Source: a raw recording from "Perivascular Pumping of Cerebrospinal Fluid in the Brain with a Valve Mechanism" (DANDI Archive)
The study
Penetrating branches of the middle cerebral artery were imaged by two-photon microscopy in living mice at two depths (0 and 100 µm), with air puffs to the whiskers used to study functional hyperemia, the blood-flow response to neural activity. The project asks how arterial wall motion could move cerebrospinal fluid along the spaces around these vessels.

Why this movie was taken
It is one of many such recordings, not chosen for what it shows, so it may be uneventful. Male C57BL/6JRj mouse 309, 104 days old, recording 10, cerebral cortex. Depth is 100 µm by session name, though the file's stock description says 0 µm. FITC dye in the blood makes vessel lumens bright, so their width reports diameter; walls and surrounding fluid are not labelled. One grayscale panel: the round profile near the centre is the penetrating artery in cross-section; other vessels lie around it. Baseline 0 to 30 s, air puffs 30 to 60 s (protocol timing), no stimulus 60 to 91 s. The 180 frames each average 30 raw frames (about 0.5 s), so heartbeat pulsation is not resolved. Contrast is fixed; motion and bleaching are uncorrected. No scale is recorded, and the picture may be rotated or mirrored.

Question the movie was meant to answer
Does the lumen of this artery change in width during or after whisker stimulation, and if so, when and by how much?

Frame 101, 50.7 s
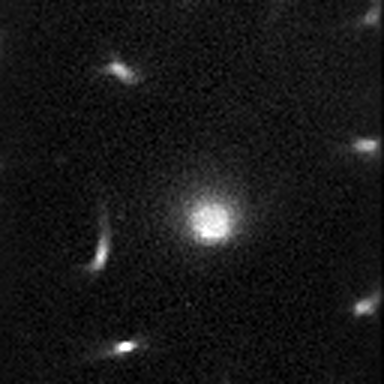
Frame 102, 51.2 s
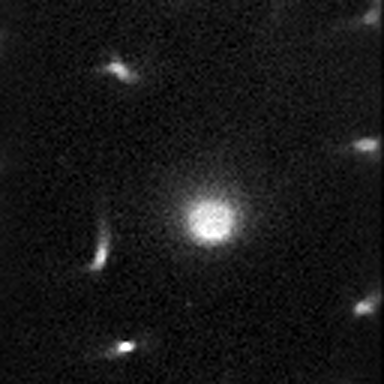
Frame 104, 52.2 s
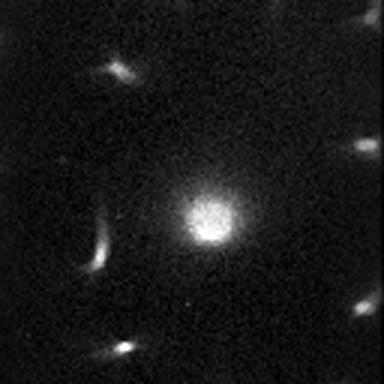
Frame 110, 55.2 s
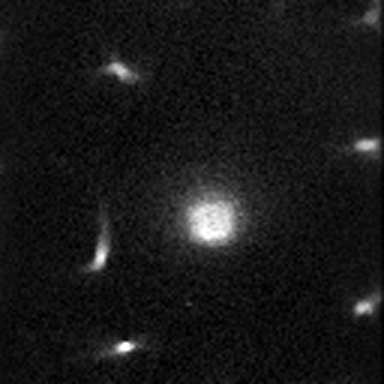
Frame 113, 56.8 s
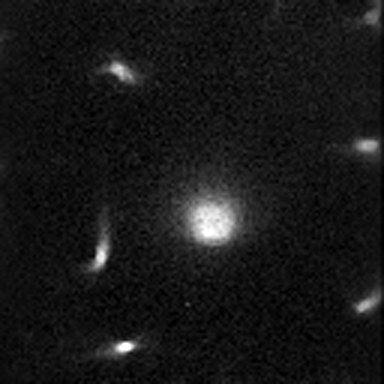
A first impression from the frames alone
A second, larger dilation bursts from full rest about 21 s into the puffs. The lumen returned fully to baseline by 42.6 s and stayed flat for eight seconds with the puffs running by protocol timing. It then widened by about 28% within roughly two seconds, exceeding the first response of about 17%. A sustained or gradually building sensory response would not be expected to return fully to rest and then open abruptly. Habituation alone would make later responses smaller. Inference: a separate drive such as a whisking bout, movement or arousal, or a low-frequency vasomotor event permitted by stimulation. The unstimulated dilation at 84.6 s shows the artery can open without puffs, but it was less than half as large, so arousal and puffs may have added together.

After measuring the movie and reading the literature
Second, larger artery dilation during continuing whisker puffs
In one of six recordings, a brain artery widened after whisker puffs began, returned fully to rest, then about 20 seconds into the nominal puff period widened again by about 30%; the cause is untested because no puff or behaviour log is available.

The deciding tests could not be run: there is no puff log, no whisker, pupil or EMG record, no z-stack and no second trial of this mouse at this depth. What follows establishes an event, not its cause.

In mouse 309 at 100 µm the artery dilated by 19% from 32.4 s, returned to its pre-puff width (ratio 0.9999) for about 7 s, then reopened from 50.2 s to +32%, or +24 to +35% by other thresholds, and was at rest by about 61 s. A smaller event began at 84.1 s, outside the puffs. Such a reopening from full rest to a higher peak is seen in 1 of 6 movies.

It is real widening. All eight edges moved outward by 5.5-7.5 px; blurring the rest image barely changed its apparent width, and the needed brightness gain (over 1.5) far exceeds the 4% seen. Averaging 0.5 s per frame cannot create an event of about 20 frames, though it would hide fast movement. Some measurements complicate this. Small-vessel sharpness fell during the dilation, one vessel already at frame 99; edge steepness changed by 13%; the field moved by about 0.7 px, partly with the onset; and neighbours were displaced unevenly. Some motion or focus change therefore accompanied the event, as cause, consequence or coincidence.

More than one dilation during the puffs occurs in 3 of 6 movies (309 r10, 313, 314). It is absent in the same mouse at 0 µm and in 310, and unclear in 311. The first onset lies at 31.7-32.7 s in all 6, so the first response is stimulus-locked; later ones vary. Two near-coincidences of onset across mice, at 50.2/50.3 s and 60.9 s, have a chance probability of about 0.02, calculated after seeing them. This weighs somewhat towards shared puff timing or offset, against a purely spontaneous cause.

The reader's separate drive is plausible but untested. I put a movement or arousal event at about 50%, uneven puffs 20%, vasomotion or drowsiness 20%, the late astrocyte-dependent phase 7% and artefact 3%. Nearest is PMC9780254 (opened), which reports running at onset and offset and a late phase of 30 s whisker hyperaemia, but as a progressive average rise. PMC9010417 reports additive locomotion. Whisking dilations in PMC7758068 are only 8-11%, which counts against whisking alone, and wakefulness here is unconfirmed.

The source paper was not readable. What remains new is a single-trial example of a known kind of variability, in one movie.

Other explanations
1. Uneven puff delivery, pause or restart (about 20%, raised after the check). For: onsets nearly coincide at 50.2 and 50.3 s (309 r10, 313) and at 60.9 s in 313 and 314; with random timing, two such pairs of movies occur with p about 0.02, one pair with p about 0.26 (post hoc). Against: 314 dilates at 45.8 s and 313 also at 41.8 s; 309 r3 and 310 r5 show nothing near 50 s; the 84 s event is outside the puffs.
2. Vasomotion or drowsy/NREM-like oscillation (about 20%). For: dilations 8.5-15 s apart in 313 and 314, an event without puffs at 84 s, and NREM arteriole peaks up to 30% reported in PMC8802326. Against: 15-29 s baselines are quiet, and intervals here are irregular (18 s, then 34 s).
3. Late astrocyte-dependent phase (about 7%; PMC9780254). For: 30 s puffs, larger late response. Against: reported as a progressive rise, not a reopening within 1 s from rest.
4. Focus shift or other artefact (about 3%). For: small-vessel sharpness fell and edge steepness changed by 13%. Against: blur and plausible brightness gain do not give +32%, and all edges moved outward. No z-stack, so a shift to a wider section of the artery was not tested directly.

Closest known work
Nearest opened: PMC9780254 (passages read): two-photon imaging of penetrating arterioles in awake mice, 30 s whisker puffs, early and late components, running at stimulus onset and offset. Same: vessel type, stimulus length, larger late response. Differs: a progressive late rise in averages. Left as new: one single-trial example in which the artery closes fully and reopens further.
PMC9010417 (passages read): locomotion adds linearly to whisker-evoked haemodynamics. Differs: 2D optical imaging, no single-artery trace in passages read.
PMC7758068 (passages read): arteriole dilation with whisking and larger dilation in sleep. Differs: no 30 s puff train in passages read.
PMC8802326 (passages read): movement and sleep can dominate haemodynamic signals. Differs: methods guide.
PMC11023696 (not opened, abstract only): vasomotion entrained by a 0.25 Hz visual stimulus. Differs: frequency-locked oscillation.

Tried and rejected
Blur and brightness gain as causes of +32%: rejected by simulation on the rest image. Repeated or spliced frames: none. Fixed rhythm: onsets 32.4, 50.2, 84.1 s are uneven. A protocol event near 50 s in every movie: seen in 2 of 6, so not universal. Offset response in every movie: detected at 60.9 s in 2 of 6; 311 r6 has a slight rise around 62 s (1.046 to 1.068) below the detection limit. Withdrawn from the first draft: 'unchanged steepness', and field motion only following onset. In 311 r6 the 50% threshold failed, so the 30% contour was used.
AVERAGING, PROJECTION, EXCERPTING: there is no depth projection. Each frame averages 30 raw frames (0.5 s); this cannot create a dilation lasting about 20 frames, but it hides heartbeat and fast jerks and blurs onset times by about 0.5 s. The movie covers all 5400 raw frames, so it is not an excerpt; the fixed contrast clips 0.04% of pixels.

